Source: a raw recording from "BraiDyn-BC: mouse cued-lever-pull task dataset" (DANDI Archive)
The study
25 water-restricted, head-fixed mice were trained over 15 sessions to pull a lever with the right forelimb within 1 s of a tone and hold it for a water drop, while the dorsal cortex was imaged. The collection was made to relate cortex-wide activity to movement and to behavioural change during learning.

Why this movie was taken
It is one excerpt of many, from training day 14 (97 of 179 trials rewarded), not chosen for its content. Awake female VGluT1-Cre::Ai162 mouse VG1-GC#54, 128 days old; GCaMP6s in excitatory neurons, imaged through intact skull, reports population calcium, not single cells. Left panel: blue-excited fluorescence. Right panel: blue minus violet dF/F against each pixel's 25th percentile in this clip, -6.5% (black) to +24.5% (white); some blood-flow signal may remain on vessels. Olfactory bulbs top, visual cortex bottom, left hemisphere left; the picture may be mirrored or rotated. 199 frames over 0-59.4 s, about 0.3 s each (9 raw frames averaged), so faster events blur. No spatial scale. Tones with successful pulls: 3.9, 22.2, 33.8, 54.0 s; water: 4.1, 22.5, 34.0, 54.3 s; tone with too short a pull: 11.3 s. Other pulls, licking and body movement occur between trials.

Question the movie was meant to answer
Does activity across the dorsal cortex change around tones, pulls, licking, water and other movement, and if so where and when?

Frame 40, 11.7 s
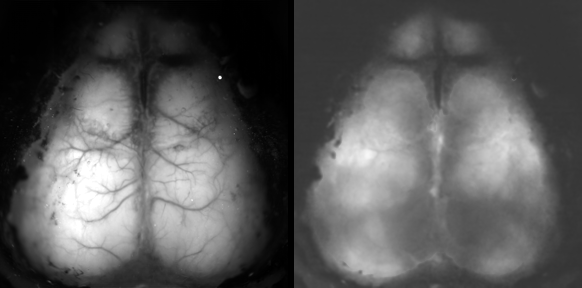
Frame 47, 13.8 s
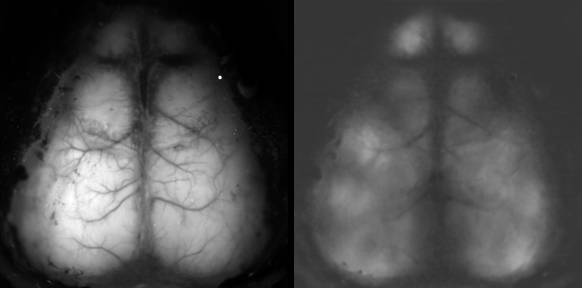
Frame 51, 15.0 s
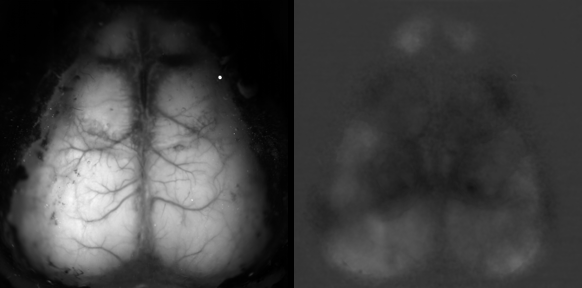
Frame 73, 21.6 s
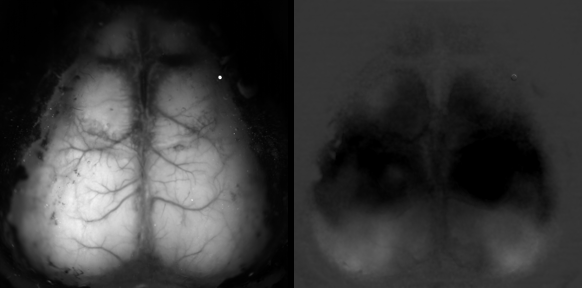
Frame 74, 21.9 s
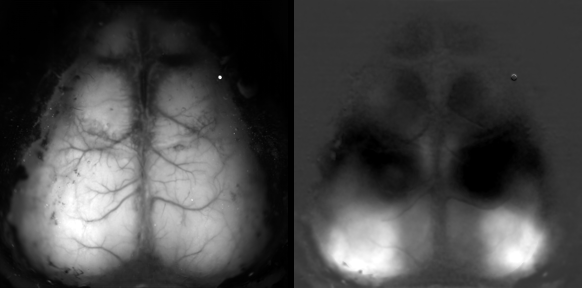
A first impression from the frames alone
One tiny fixed focus in left lateral cortex lights up around most pulls, with no equally compact right partner. Seen: what the notes call a hot spot at 11.7 s and a persistent focus at 59.4 s appear to be the same small site. It stands out from its surroundings at 11.7-13.8, 25.2, 35.4-37.5, 42.3-44.1, 55.8-57.9 and 59.4 s, and is faint at 18.6 s. It outlasts the wider activation at 37.2 and 44.1 s, and persists at 59.4 s when the right hemisphere is the more active. It is absent from the 0.0 s frame, when the parietal patch is bright, so it is not simply a brighter copy of that patch. Inference: if the picture is not mirrored, it lies opposite the pulling limb and could be a forepaw or digit field driven by lever contact. That would make it a cleaner marker of the trained limb than the broad left bias. Its place at a vessel fork means locally thin bone or an uncorrected vessel edge could also sharpen it.

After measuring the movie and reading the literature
Fixed cortical dot mostly amplifies its surroundings
A small bright dot in one mouse's left touch cortex is real and sits in the same place in clips from three training days, but most of its brightening follows the tissue around it, and no signal tied to lever pulls could be shown.

What could not be tested comes first. Raw violet frames, a forepaw touch map and whole sessions were not available. The body part and the cause of the dot's strength are therefore open.

The dot itself is real. In seven clear frames it stays within about 1-2 px of one site, in the wedge below a vessel fork, and it is also present in the raw blue panel. It returns in 3 of 3 clips of this one mouse, on days 7, 11 and 14. No claim is made for other animals.

It is not a shown marker of pulling. Contrast with the ring rose after 24 of 50 pulls across the three clips. Most of that is gain: the spot follows its ring with slopes 1.19-1.23 and r 0.985-0.996. After removing gain, 14 of 50 pulls rose and 12 of 50 fell, and the event-locked mean was null in 3 of 3 clips. On day 14, none of 3 pulls without licking raised it.

Several results speak against a pure gain account. Gain explains only 54% of contrast variance on day 14, against 78% and 81% on the other days. Residuals reach 3% near 36 and 59 s. The day-14 residual correlates with lever (r 0.41), though this falls to 0.10 before 53 s. It correlates weakly with licking on days 14 and 11. These may be real departures, or the surroundings may simply contain more than one functional area (inference).

The missing right partner is relative. A weaker compact site lies near the mirror position on days 14 and 11, and is almost absent on day 7.

Could processing have made it? Violet subtraction and damping did not: blue alone gives slopes 1.19-1.25. Violet rebuilt from 8-bit video does not follow the dot on two days and follows it weakly on day 7 (r 0.31). Averaging nine frames blurs timing, so fast lever transients could be missed. Display clipping hides contrast near 12 s. The excerpts are one minute each, so a weak pull signal could be missed. Optical gain through skull cannot be excluded.

Cause is split. The dot is in the top 0.3% for local baseline brightness in 3 of 3 clips, which suggests a clearer window, but brightness explains at most a quarter of the gain. A paired site in another mouse hints at anatomy, found after looking.

The source paper's text reports area-averaged activity around pulls. The nearest paper opened, PMC10097678, shows broad contralateral forelimb S1 activation by limb movement. What is left as new is a stable local gain difference in one mouse: mainly a caution that local contrast should be gain-corrected before being read as a limb signal.

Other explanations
1. Lever- or digit-driven field of the trained limb, as a selective marker (about 8%). For: left side is opposite the pulling paw if unmirrored; on day 14 gain-removed residual correlates with lever, r 0.41, 0 of 180 circular shifts as high; large residual rises at 22.4, 41.4, 54.2 and 58.0 s. Against: r is 0.10 before 53 s; no event-locked effect in 3 of 3 clips; no lever correlation on days 7 or 11 (r -0.06, 0.07). A forelimb area that shares its neighbours' signal is not excluded.
2. Licking or orofacial field (about 7%). For: lick correlations above; on day 14 every pull with a clear rise also had licking (8 of 8). Against: residual is negative during 4.1-11 s licking, lick-only frames average -0.13, no lick correlation on day 7.
3. Blood flow or vessel edge (about 5%). Violet rebuilt from both panels does not follow the contrast on day 14 or 11 (r 0.02, 0.07), but does weakly on day 7 (r 0.31, slope 0.12). This test rests on 8-bit video and cannot exclude an optical gain effect.
4. Noise, motion or display: not the source, given the fixed site in 3 of 3 clips and presence in the left panel; ceiling clipping affects single frames.

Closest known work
PMC10097678, opened in passages, nearest: wide-field calcium imaging through clear skull; passive forelimb movement activates contralateral forelimb S1 and extends to M1. Same: forelimb-related S1 in wide-field imaging. Differs: controlled stimulus and broad area. Left as new: only a stable small high-gain dot in one mouse, cause unknown.
PMC12307678, opened: same dataset, area-averaged SSp-ul around pulls; no small focus described.
PMC3334974, not opened, search text only: localized contralateral S1 fluorescence to forepaw vibration through the skull.
PMC3400596, not opened, search text only: voltage-dye foci for paw stimulation in rats.
Searches on optical heterogeneity and skull scattering returned no matching report; they match titles and abstracts only.

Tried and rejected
Exact mirror-point test: empty, but a wider search found a weaker right site in 2 of 3 clips. Lever against lick regression: collinear on day 14 (unique lever R2 0.11, lick 0.02 of the residual). Event-locked gain-removed test: null in 3 of 3 clips. Baseline brightness as the whole cause: accounts for a quarter of the gain or less. Gain created by violet subtraction or damping: rejected, blue alone shows it, though the left panel reaches 255 at the site on day 14 and may understate that slope. Other mice: VG1-GC#51 has a bilateral pair of compact sites, slopes 0.104 and 0.095, L-R r 0.86, one of them not locally bright; this speaks for anatomy rather than optics, but the sites were chosen after looking. The contrast series in a check are in raw grey levels and were not used.

